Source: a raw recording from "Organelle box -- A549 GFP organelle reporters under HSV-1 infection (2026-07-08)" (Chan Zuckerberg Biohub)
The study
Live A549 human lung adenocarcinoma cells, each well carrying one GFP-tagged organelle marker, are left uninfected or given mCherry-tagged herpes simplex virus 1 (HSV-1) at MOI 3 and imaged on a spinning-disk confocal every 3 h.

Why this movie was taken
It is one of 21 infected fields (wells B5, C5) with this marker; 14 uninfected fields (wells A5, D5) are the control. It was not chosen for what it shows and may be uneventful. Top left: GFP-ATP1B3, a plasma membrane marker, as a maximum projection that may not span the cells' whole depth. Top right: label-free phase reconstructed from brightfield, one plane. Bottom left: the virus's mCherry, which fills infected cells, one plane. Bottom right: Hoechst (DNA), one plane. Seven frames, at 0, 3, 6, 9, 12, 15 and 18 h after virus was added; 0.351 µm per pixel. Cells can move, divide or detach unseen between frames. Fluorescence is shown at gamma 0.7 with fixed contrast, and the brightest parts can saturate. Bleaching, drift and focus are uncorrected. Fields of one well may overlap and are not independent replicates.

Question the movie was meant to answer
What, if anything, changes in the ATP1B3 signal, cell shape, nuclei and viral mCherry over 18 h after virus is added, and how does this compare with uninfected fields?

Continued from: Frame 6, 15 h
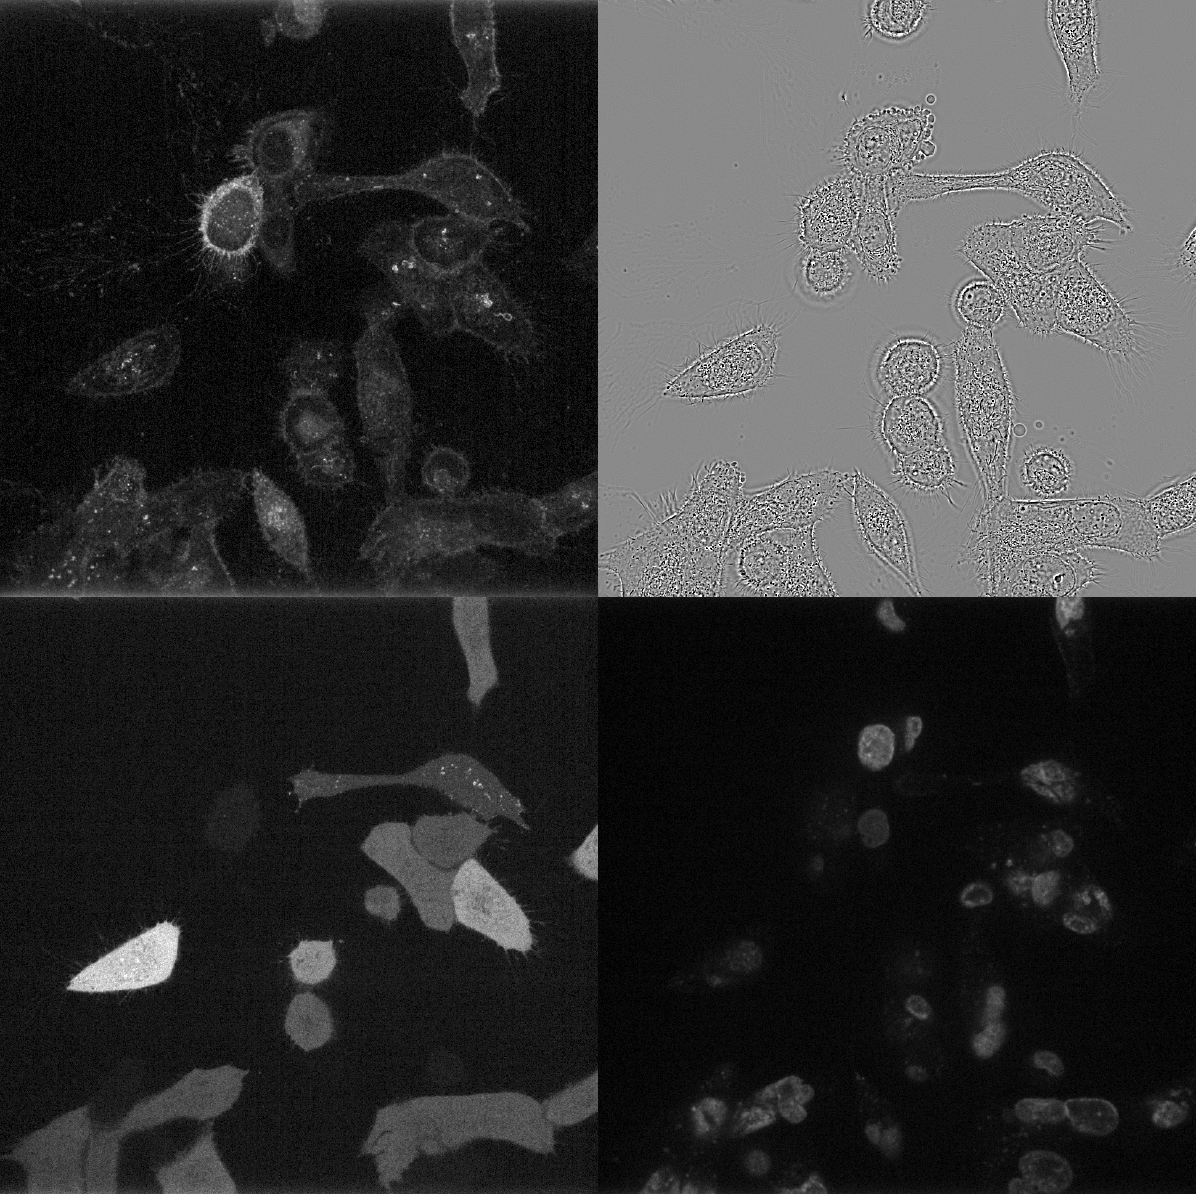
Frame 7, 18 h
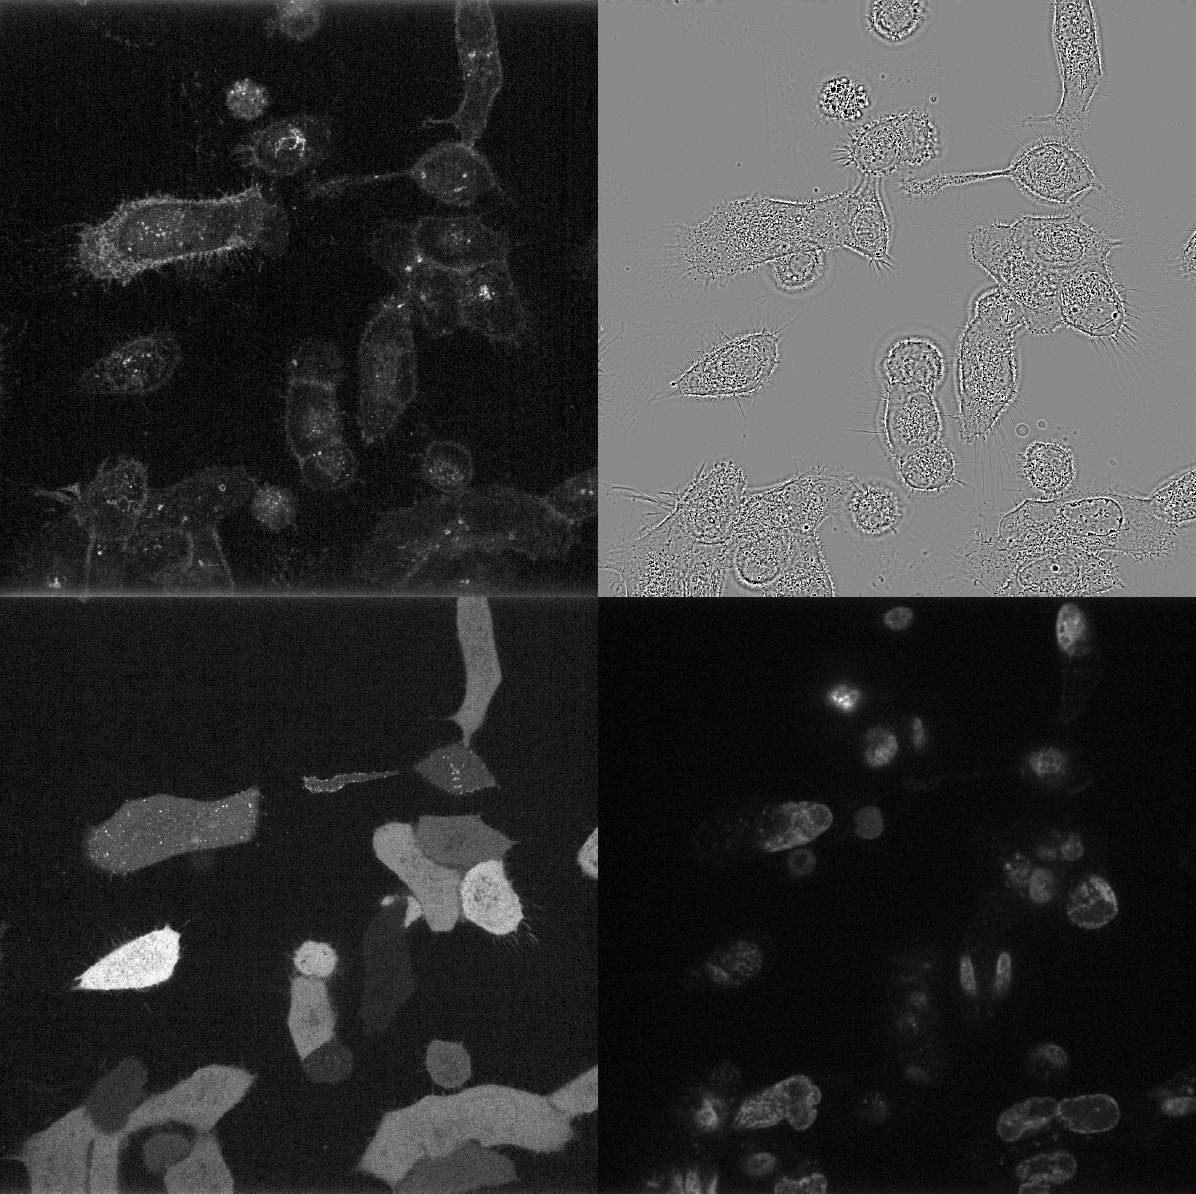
Infection now shows in most cells, with new mCherry in the elongated middle cell, the lowest cell of the central column and cells at the lower left. mCherry rises strongly in the ATP1B3-rich cell, which has re-spread, so its contraction was reversible and not terminal viral rounding. The spindle cell, still weakly positive, has pulled back to a compact body with a thin tail.

The brightest right-hand cell has rounded; its nucleus appears larger, with peripheral Hoechst clumps and mCherry-poor patches. A lower-right nucleus keeps a Hoechst-bright rim. Similar coarse or rimmed nuclei occur in another infected well but not in uninfected fields. In other work, expanding HSV-1 replication compartments push host chromatin to the nuclear edge (PMC6832731), which fits, though viral DNA is not labelled here.

Damage does not track mCherry cell by cell: a lower cell rounded without it, and a granular cell with condensed Hoechst, probably dying, appeared beside the remains of the upper column. An mCherry-negative cell there has an ATP1B3 tangle. Tangles like it were seen in another infected well but not in four uninfected fields, so they probably accompany infection, and this cell may be infected without visible reporter.

Surface ATP1B3 persists, but its level over cells is about a fifth of that at 0 h, against 71 to 95% in uninfected fields, where the cells also divided and grew toward confluence.

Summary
A549 cells hold Na⁺/K⁺-ATPase at their surface, anchor through adhesions and pull with actomyosin. From other work, HSV-1 expresses and replicates its genome in the nucleus while suppressing host synthesis. mCherry was absent at 0 and 3 h, barely above background in two cells at 6 h, obvious in a few cells at 9 h, then rose and spread unevenly until most cells showed it at 18 h. Late-appearing cells may be slow primary infections or secondary ones. Cells retracted, contracted, sometimes re-spread and were probably lost, so their cover fell from about 69% of the field to about 48%. ATP1B3 still marked surfaces at 18 h but had fallen to about a fifth of its starting level, with weaker contacts and relatively prominent puncta. Some mCherry-positive nuclei had patchy or rimmed chromatin at 15 to 18 h. One probably dying cell appeared at 18 h.

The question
With uninfected fields, the movie answers the question in large part. Four uninfected fields (two wells) never showed mCherry, grew from 62–91% to 93–100% cover with mitoses, and kept 71–95% of their ATP1B3 level. An infected field in a second well matched this movie: cover fell from 59 to 46% and ATP1B3 to about a quarter. Loss of cover and ATP1B3 dimming therefore go with infection; both had begun by 6 h, before most cells showed mCherry, and reached mCherry-negative cells. Bleaching alone cannot explain the dimming, although bleached or degraded pump not replaced after host shutoff could. In other work, many plasma membrane proteins fall at the HSV-1-infected cell surface by 6 h more than in whole cells, suggesting sequestration (PMC7539533); ATP1B3 was not checked there. Coarse or rimmed chromatin at 15 to 18 h occurred in both infected fields and not in the controls; lobed nuclei occur in both conditions. Fields within a well are not independent, so this rests on two infected and two uninfected wells.

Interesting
1. The brightest right-hand cell developed peripheral chromatin clumps and mCherry-poor nuclear patches by 18 h. Replication compartments may displace chromatin, as described elsewhere (PMC6832731). I am fairly confident that the pattern accompanies infection, less so of the cause. Staining ICP8 or labelling new viral DNA with EdC, with a viral polymerase inhibitor and z-stacks, would test this.

2. The ATP1B3-rich cell contracted by 12 h, before detectable mCherry, then re-spread by 18 h as mCherry rose. Its contraction was therefore reversible. Cells retract across infected but not uninfected fields, even without visible mCherry, so early infection or a signal from neighbours may drive it. Faster imaging with actin and adhesion markers, a ROCK inhibitor and inactivated virus would help separate these.

3. ATP1B3 formed tangles, clumps and rings near nuclei in right-hand cells at 12 to 15 h, and a tangle in an mCherry-negative cell at 18 h. Tangles also appeared in the other infected well but were not seen in uninfected fields, so I have moderate confidence in a link to infection and low confidence in their identity: secretory or endocytic membrane, or surface folds. Surface-only ATP1B3 labelling, Golgi and endosome markers, and z-stacks could separate these.

